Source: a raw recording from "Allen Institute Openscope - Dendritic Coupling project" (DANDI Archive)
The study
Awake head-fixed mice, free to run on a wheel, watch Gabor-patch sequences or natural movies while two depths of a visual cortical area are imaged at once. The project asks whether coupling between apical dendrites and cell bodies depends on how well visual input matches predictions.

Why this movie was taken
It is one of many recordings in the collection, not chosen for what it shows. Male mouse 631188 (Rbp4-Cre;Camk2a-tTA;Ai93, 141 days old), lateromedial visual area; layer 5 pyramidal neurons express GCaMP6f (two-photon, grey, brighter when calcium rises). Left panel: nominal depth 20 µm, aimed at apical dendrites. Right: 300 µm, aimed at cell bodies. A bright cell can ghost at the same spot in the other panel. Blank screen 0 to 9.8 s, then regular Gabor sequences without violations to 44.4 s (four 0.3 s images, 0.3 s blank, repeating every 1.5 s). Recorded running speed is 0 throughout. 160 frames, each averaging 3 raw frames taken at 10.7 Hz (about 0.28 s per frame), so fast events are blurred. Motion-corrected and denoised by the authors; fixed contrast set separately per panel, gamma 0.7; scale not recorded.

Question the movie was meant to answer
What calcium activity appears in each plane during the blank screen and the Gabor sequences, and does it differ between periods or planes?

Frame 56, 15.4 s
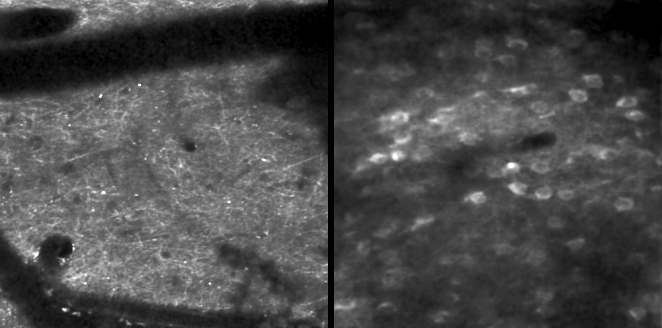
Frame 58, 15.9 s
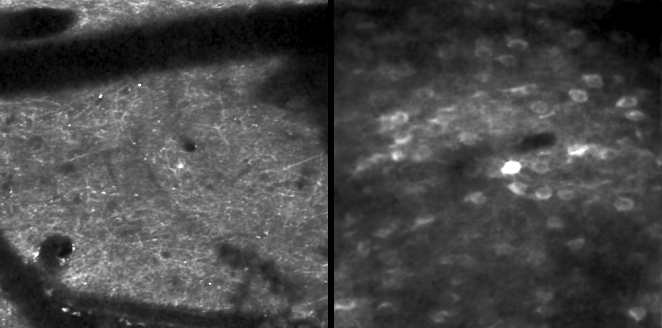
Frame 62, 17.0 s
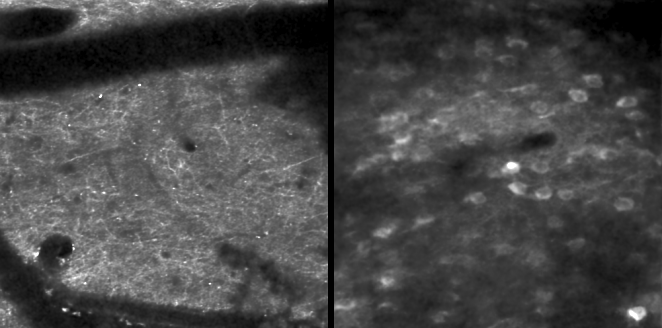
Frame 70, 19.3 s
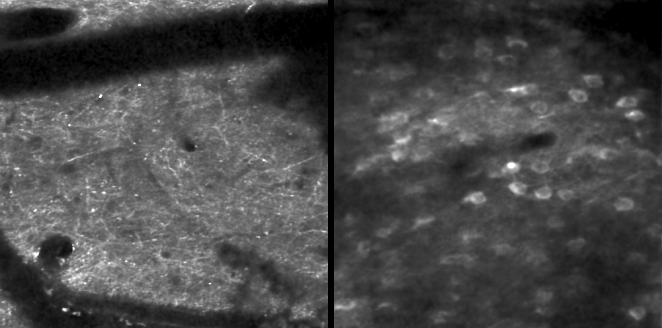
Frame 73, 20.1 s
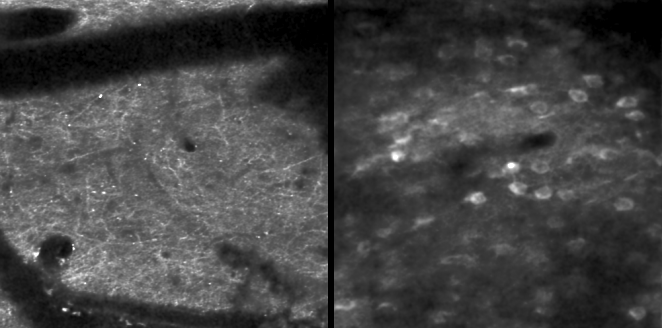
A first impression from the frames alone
Flashes of the candidate branch come in runs, suggesting a slow gate on somatic invasion of layer 1. Seen: the process flashes with the round soma at 12.6, 14.8 and 19.5 s, stays dark at the saturated bursts of 26.2 and 38.3 s, with no flash noted at the weaker rises of 31.6 and 36.9 s, then flashes again at 41.6 to 41.9 s while other layer 1 branches are active. Soma brightness does not separate success from failure, since 26.2 s was saturated. Established: back-propagation into tufts depends on dendritic excitation, inhibition and neuromodulation. Inference: invasion may depend on a slowly changing dendritic state rather than failing at random. The parent link is untraced, and slow depth drift could hide a thin process.

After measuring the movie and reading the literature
Layer 1 branch follows some strong cell-body bursts
In one mouse and one 44-second clip, a thin process near the brain surface lit up with four of six strong calcium bursts of a cell body almost directly below it and stayed dark at two of comparable strength, which is too few events to show that hits and misses come in runs or are controlled by a slow switch.

The slow-gate reading fails its one runnable test and lacks the others. For this one pair, large bursts went hit, hit, hit, miss, miss, hit; so few runs arise by chance 40% of the time (7% if three weak bursts count as misses). Tracing, pupil, axial position and the full session were not available.

Layer 5 pyramidal cells send an apical dendrite to layer 1, and calcium there need not follow the cell body. Here a straight superficial process runs from almost directly above a round deep soma. It rises by 26 to 74 units with 4 of 6 large soma bursts (12.6, 14.8, 19.5, 41.6 s) and by at most about 2 units at the other two (26.2, 38.3 s), against noise below 1. Three weaker bursts gave little or nothing. The soma saturates, so I measured its unsaturated surround: the missed large bursts (13.6, 9.7) lie within the hit range (8.2-19.1). The soma's crosstalk ghost is visible at both misses without the line, so the line is not crosstalk.

The link is probable, not proven. All four flashes fall on soma bursts, and this soma is the best match in the deep plane, p=0.009 to 0.028 after correcting for searching that plane, but not for choosing this process.

Several measurements cut against a clean dropout. Nearby static puncta changed around 36.9 to 38.3 s, so that miss may be a focus change; they looked normal at 26.2 s. One hit had an outlying soma footprint. Both large misses fall at the same stimulus phase, within frame resolution. The process was dimmer just before the large misses than before hits, which would suit a slow state; but two weak bursts failed from intermediate levels, and about 3 s earlier the levels no longer separate hits from misses. Other layer 1 activity was low at both large misses, but also at the first hit, and high at a weak failure. A gate would have to reopen within 3.3 s.

Five other movies could not test runs. One holds a doubtful dropout from a distant soma, one a graded response, and one pair followed all 4 bursts.

The kind of event is known. Francioni and colleagues report about 40% of somatic events lost before the tuft, mostly small, and explicitly note relatively large ones absent distally (PMC6974354). A review already treats invasion as a modulated probabilistic gate (PMC13050696). What remains is one probable extra case in LM. Cause and mechanism are untested.

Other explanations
(1) Different neuron or axon sharing drive. For: untraced, dense plane, pair chosen after viewing, superficial choice uncorrected. Against: 4/4 coincidence and deep-plane-corrected p=0.009-0.028. 0.25-0.3. (2) Slow axial drift. For: static puncta near the process lose contrast at 36.9-38.3 s (median 0.92, 0.965), pattern anticorrelated with 19.5 s (-0.60); process baseline lower before the large misses (15.9, 16.8) than before hits (20-30). Against: at 26.2 s puncta contrast is normal (1.03) and resembles 19.5 and 41.6 s (+0.34, +0.42); baseline there equals or exceeds the blank period (14.8). Puncta may themselves be active, so this is a weak proxy, not a z measurement. May explain 38.3 s; about 0.15 for both. If 38.3 s is lost to focus only 1 miss remains. (3) Equal-looking bursts with different spike rate: not testable. (4) Layer 1 drive: branch counts elsewhere 30, 29, 13 at three hits and 4, 1 at large misses, but 2 at the 12.6 s hit and 9, 47, 11 at weak misses: mixed. (5) Stimulus phase: both large misses peak at 1.45-1.46 s of the 1.5 s sequence, hits at 1.27, 0.50, 0.75, 0.31, weak misses 0.54, 0.75, 0.06. Frames last 0.28 s and n=2, so not evidence, but not excluded. (6) Slow gate: must switch within 3.3 s (38.3 to 41.6 s). (7) Crosstalk as source of the line: rejected, the ghost is a round patch that persists at misses. (8) Processing: see tried_and_rejected.

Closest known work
Nearest, opened: PMC6974354 (Francioni 2019), awake mouse V1 layer 5, semi-simultaneous soma, trunk and tuft. Same: 1.4% of tuft events lack a somatic event, about 40% of somatic events are lost before the tuft, mostly small; it also states that relatively large soma and proximal-trunk transients were not detected distally (Fig. 3B iii-iv, 3C, Videos 1-2 by caption) and suggests active inhibition along the trunk. Coupling did not change with vision or locomotion. Differs: V1, sparse, reconstructed cells; no serial-order test in the passages I read. Left as new: only one more probable case, in LM, untraced; the serial dependence that would be new is not shown. PMC13050696 (2026 review, opened): bAP invasion as a probabilistic gate modulated by excitation, inhibition, neuromodulators and recent activity. PMC13537764 (opened): frontal L5 tufts and somata imaged on alternate days; no event-wise test in the passages read.

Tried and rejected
Not runnable: tracing, pupil, z-stack position, full session (480 of 42277 raw frames shown). Rejected: crosstalk; lateral motion, at most 0.3 px; soma size among large bursts; soma burst duration, 3, 1, 2, 2 frames at hits v 3, 2 at large misses. Unresolved: two cells within the soma mask (14.8 s footprint outlier, saturation); layer 1 branch count (mixed); stimulus phase. Could processing have made it? Single optical planes, no projection, so a branch just out of plane would be missed. Averaging 3 raw frames blurs but cannot erase a flash that at hits gives +26 to +74; it hides spike timing and rate. Temporal denoising (image correlated over a few seconds) could shift resting levels; selective erasure at 2 bursts is unlikely but untested without raw data. Excerpting 44 s leaves 6 large bursts and can by itself create an apparent run. A check failed on a missing module.

